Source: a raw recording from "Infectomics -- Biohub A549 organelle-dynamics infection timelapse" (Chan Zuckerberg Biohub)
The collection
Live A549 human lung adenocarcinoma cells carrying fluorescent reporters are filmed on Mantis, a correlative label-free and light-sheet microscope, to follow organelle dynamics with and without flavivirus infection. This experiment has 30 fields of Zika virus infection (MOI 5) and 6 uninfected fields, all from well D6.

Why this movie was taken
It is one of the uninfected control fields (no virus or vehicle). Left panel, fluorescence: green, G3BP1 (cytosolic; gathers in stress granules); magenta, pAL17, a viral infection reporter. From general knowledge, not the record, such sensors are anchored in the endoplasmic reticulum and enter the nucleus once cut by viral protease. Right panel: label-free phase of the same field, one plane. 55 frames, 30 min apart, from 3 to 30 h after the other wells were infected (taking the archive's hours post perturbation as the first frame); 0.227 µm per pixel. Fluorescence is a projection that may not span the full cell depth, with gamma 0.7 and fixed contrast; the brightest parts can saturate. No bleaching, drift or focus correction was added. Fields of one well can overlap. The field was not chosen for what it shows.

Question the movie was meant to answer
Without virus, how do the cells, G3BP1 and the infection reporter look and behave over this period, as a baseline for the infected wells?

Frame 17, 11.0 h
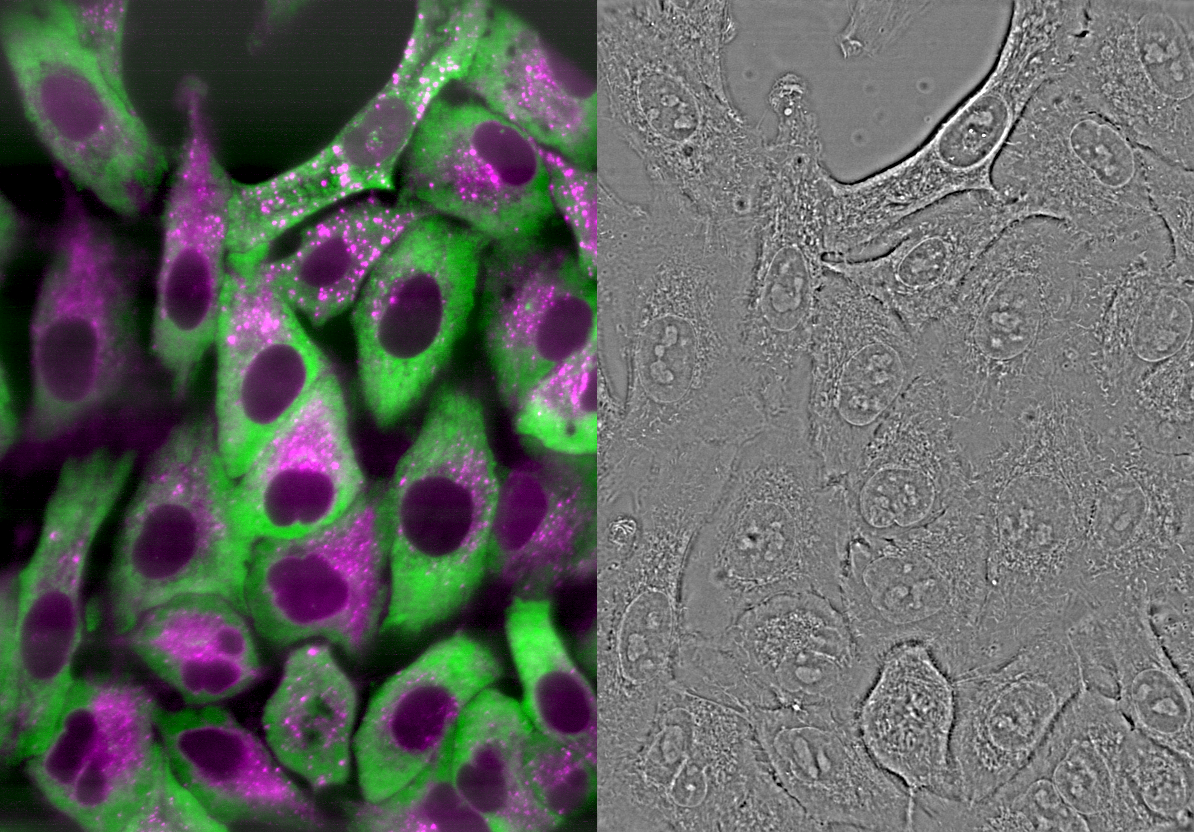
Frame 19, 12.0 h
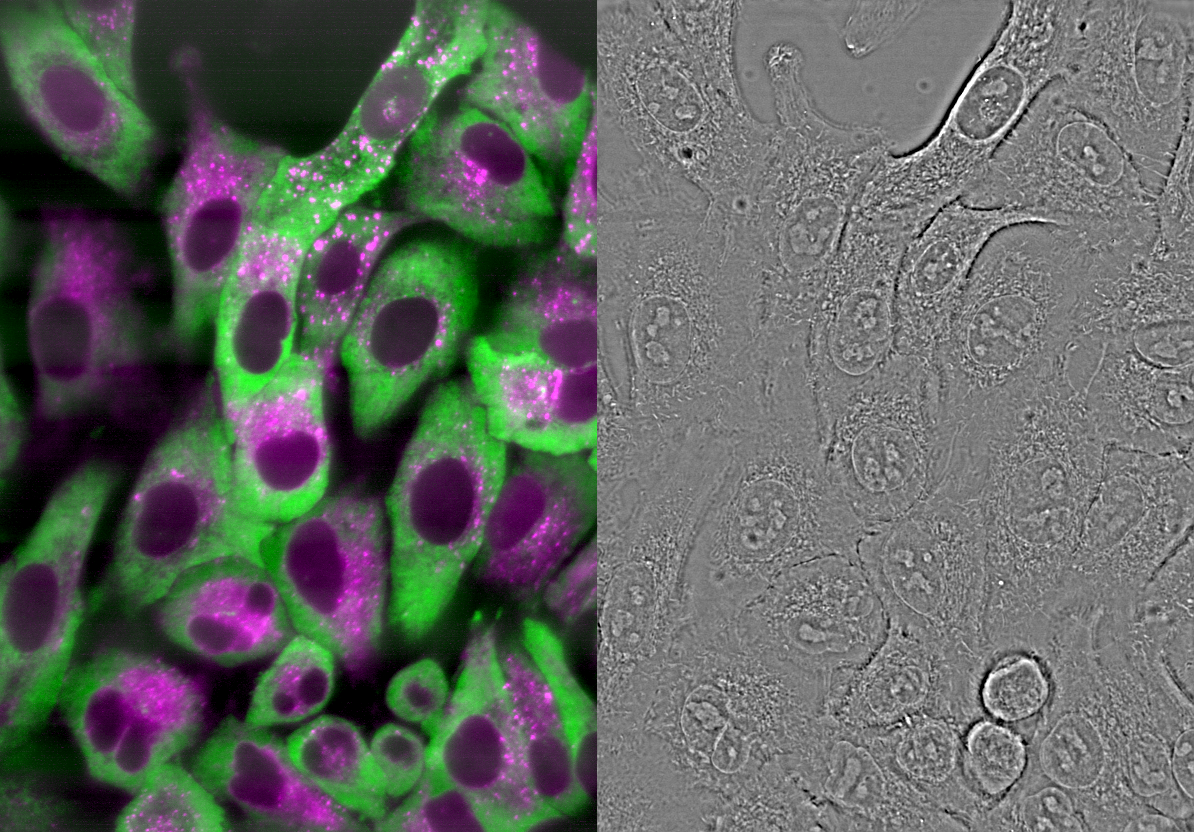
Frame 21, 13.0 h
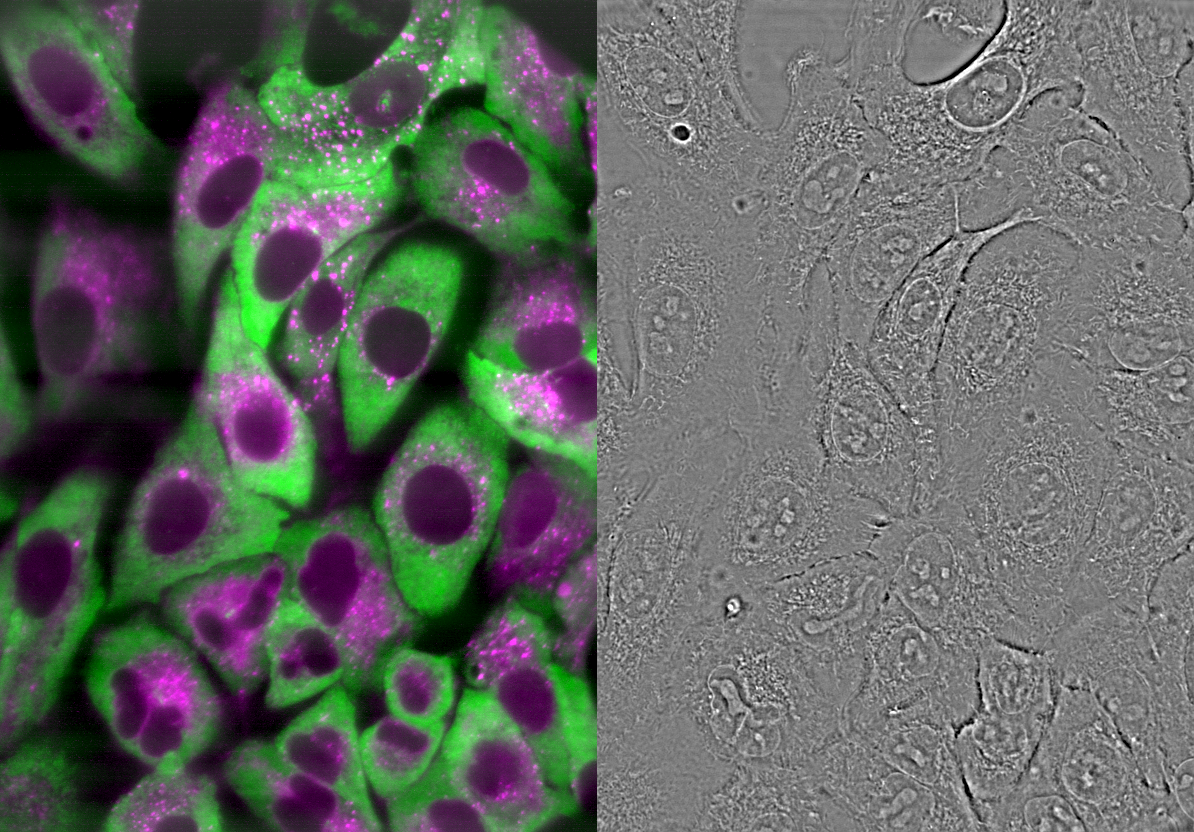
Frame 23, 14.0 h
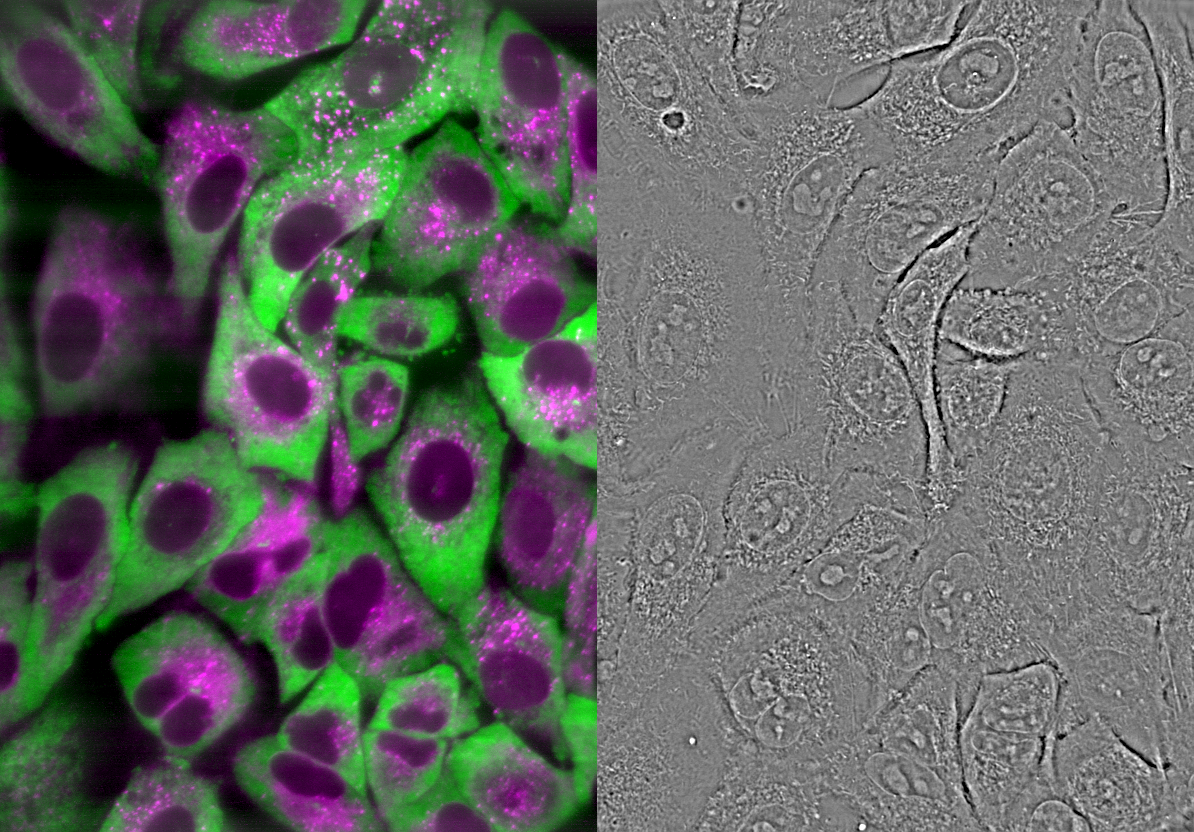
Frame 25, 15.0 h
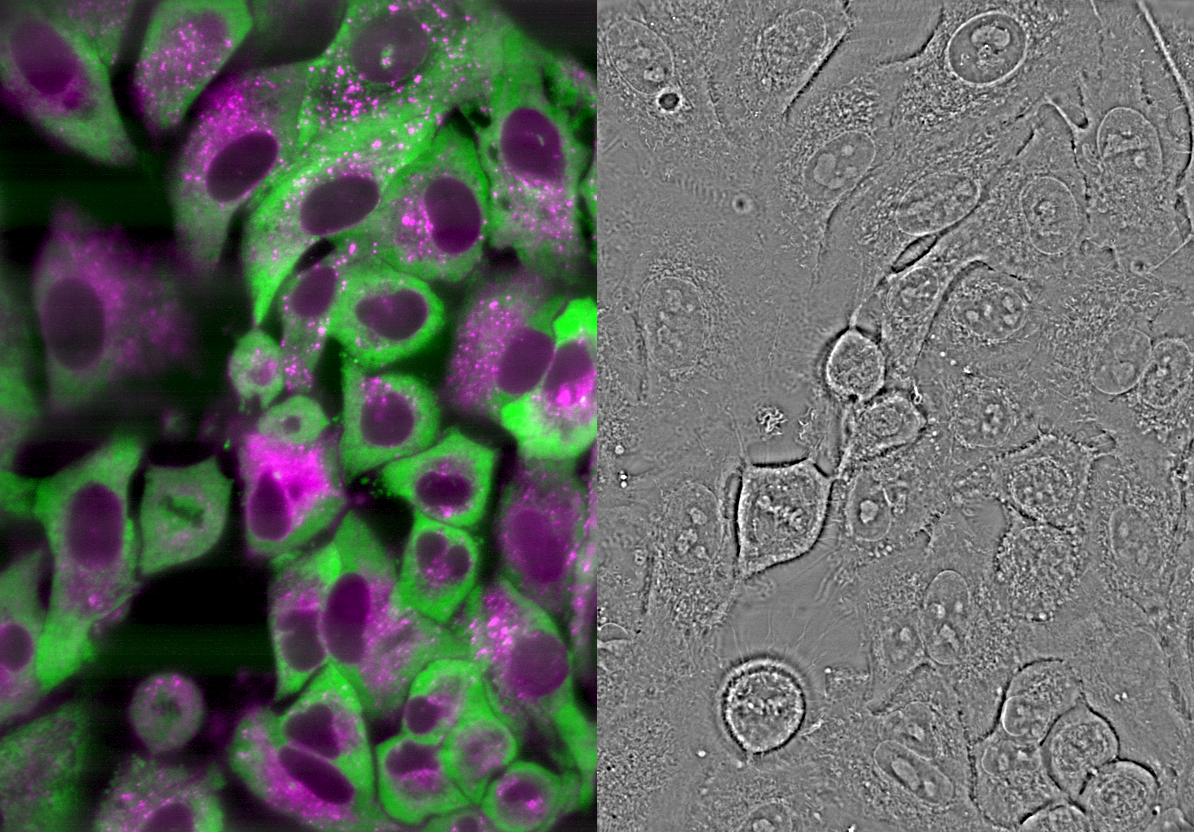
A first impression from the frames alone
Divisions before about 25 h mostly separate along one shared axis, the one along which cells had moved into the gap. Seen: most resolvable daughter pairs lie one above the other along the axis from the sheet interior to the former gap. Examples are the pairs at 10.5, 12.0, 14.0, two at 15.0, 16.5, 17.5, 19.0 on the left, and 24.5-25.0 h. The metaphase bar at 13.5 h lies across this axis. Several mother cells, such as the two G3BP1-rich cells at 13.0 h, were elongated along it beforehand. Exceptions exist: the former left front cell's daughters sit side by side at 17.5-18.5 h, and the 26.5 and 30.0 h pairs are oblique or side by side. Established: spindles often align with the interphase long axis or tissue tension. Inference: gap-closing migration left a shape or adhesion memory that oriented divisions and faded as the sheet filled. I judged this by eye from contact sheets and made no angle measurements.

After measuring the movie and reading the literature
Cells filling a gap divide along one axis
In one field where uninfected lung cancer cells moved up into an empty gap, 19 of 20 divisions in the first day split closer to the direction of movement than across it, probably because the dividing cells were already stretched that way, although one gap cannot show that the movement was the cause.

At the start of this control movie a large cell-free gap occupies the upper and central field. The sheet below drifts upward (1.4-1.8 px per frame) and fills it by about 14 h. From about 9.5 h many of these cells divide.

SEEN. I found 20 divisions up to frame 45 and read each daughter axis by hand. In 19 of 20 it is closer to vertical, the gap direction, than to horizontal, but in only 11 of 20 within 30 deg. Mean axis 95 deg, R=0.59, p=0.0006 without assuming an axis. The 10 divisions the first reader did not list are also 10 of 10, though alone they give p=0.09. The exception is the former left-front cell.

The bias is local. The four other control movies reduce to an overlap of this site and two other sites. Those give 8/16 and 10/21 vertical; difference from main p=0.0045. The overlap's seven extra divisions are only 4/7. The same projection was used everywhere, so it is an unlikely cause.

WHY is less certain, and the decisive tests are missing: no second filling gap facing another way, no adhesion or tension signal, no blind cell outlines. Nuclei in main were themselves mostly vertical early (89% in frames 3-12), becoming less so later. Yet this does not fully explain the divisions: time-matched nuclei predict 13.7 of 20 vertical, against 19 seen (p=0.004), and neighbours' axes predict poorly. The mother's own shape does better: 13 of 15 scored mothers divided within 30 deg of it (p=0.0005), but five were not scored and most of those mismatch by nuclear axis, so the floor is 13 of 20. By eye, not blind, all 11 clearly elongated main mothers followed their long axis. The nuclear axis alone is weak (p=0.13 in main), and one cell at another site divided across its long axis.

I therefore favour the ordinary long-axis rule at about 65%. A longer-lasting adhesion or tension memory is not shown but is not excluded; the excess over background is its best support. That migration caused the stretching is an inference from one gap. Fading after 25 h rests on four divisions and cannot be judged.

The nearest opened paper, PMC10366257, finds cell axis, migration and division aligned after stretch; PMC12193269 shows the rule and its exceptions in HeLa and 3T3; PMC7521479 explains it without a fixed memory. The record has no paper. What is new is one A549 example with counts.

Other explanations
(1) A retained adhesion, retraction-fibre or tension memory, beyond shape at mitotic entry (the reader's inference): about 18%. For: divisions exceed the time-matched nuclear background (p=0.004) and stay 10/11 vertical in frames 27-45 when nuclear order has dropped (expected 7.2, p=0.06). Against: the mother's own shape accounts for most scored cases (13/15); adhesion not imaged; the cell that travelled furthest (363 px) divided 48 deg off its path.
(2) Chance, unblinded reading or neighbour dependence in one field: about 14%. For: one gap, hand-read angles, overlap field 4/7, unlisted divisions p=0.09. Against: p=0.0006 over all found divisions.
(3) Microscope, projection or stage axis: about 3%. Against: other sites under the same projection centre near 50 deg, and their nuclei have no consistent vertical bias. The projection hides tilt in depth, and 30-min sampling means daughters can turn up to half an hour after anaphase; both add scatter rather than a vertical bias. No averaging or cutting of frames is involved.

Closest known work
NEAREST OPENED: PMC10366257 (opened): stretched osteoblasts; cell alignment, migration and division axis coincide, explained by the long-axis rule. Same: the three axes agree. Differs: imposed stretch, not a gap. What is left as new: one A549 gap-filling field showing it, with counts.
PMC12193269 (opened): HeLa/3T3; most spindles follow the interphase long axis, prometaphase shape predicts better, a subset does not align. Same rule and exceptions; no sheet closure.
PMC7521479 (opened): interphase long axis can be read by the spindle without a fixed physical memory. Bears on the memory claim.
PMC11419669 (opened): fly pupal wounds; division orientation to the wound was rather unbiased. Opposite result, other tissue.
PMC4708010 (opened): review; passages read do not show this. PMC6131553, PMC10372565 (opened): no match for the division-axis terms.
PMC6381790, PMC5216124, PMC7614879, PMC4910015: abstracts only.
From memory, not found by search: a study of division axes in directed MDCK sheet migration, which would be nearer.

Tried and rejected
Image-axis artefact: rejected. General sheet alignment as the whole cause: rejected by the time-matched test, p=0.004; my earlier comparison with fixed 89% or 80% backgrounds was too generous and is withdrawn. Neighbours' nuclear axis: poor predictor. Mother's nuclear axis: weak, not significant in main. Path direction, 8 hand-tracked mothers: mean 22 deg off. Local block-motion order: weak, R about 0.14. Fading: untestable, 4 late divisions. No pictures returned in checks.

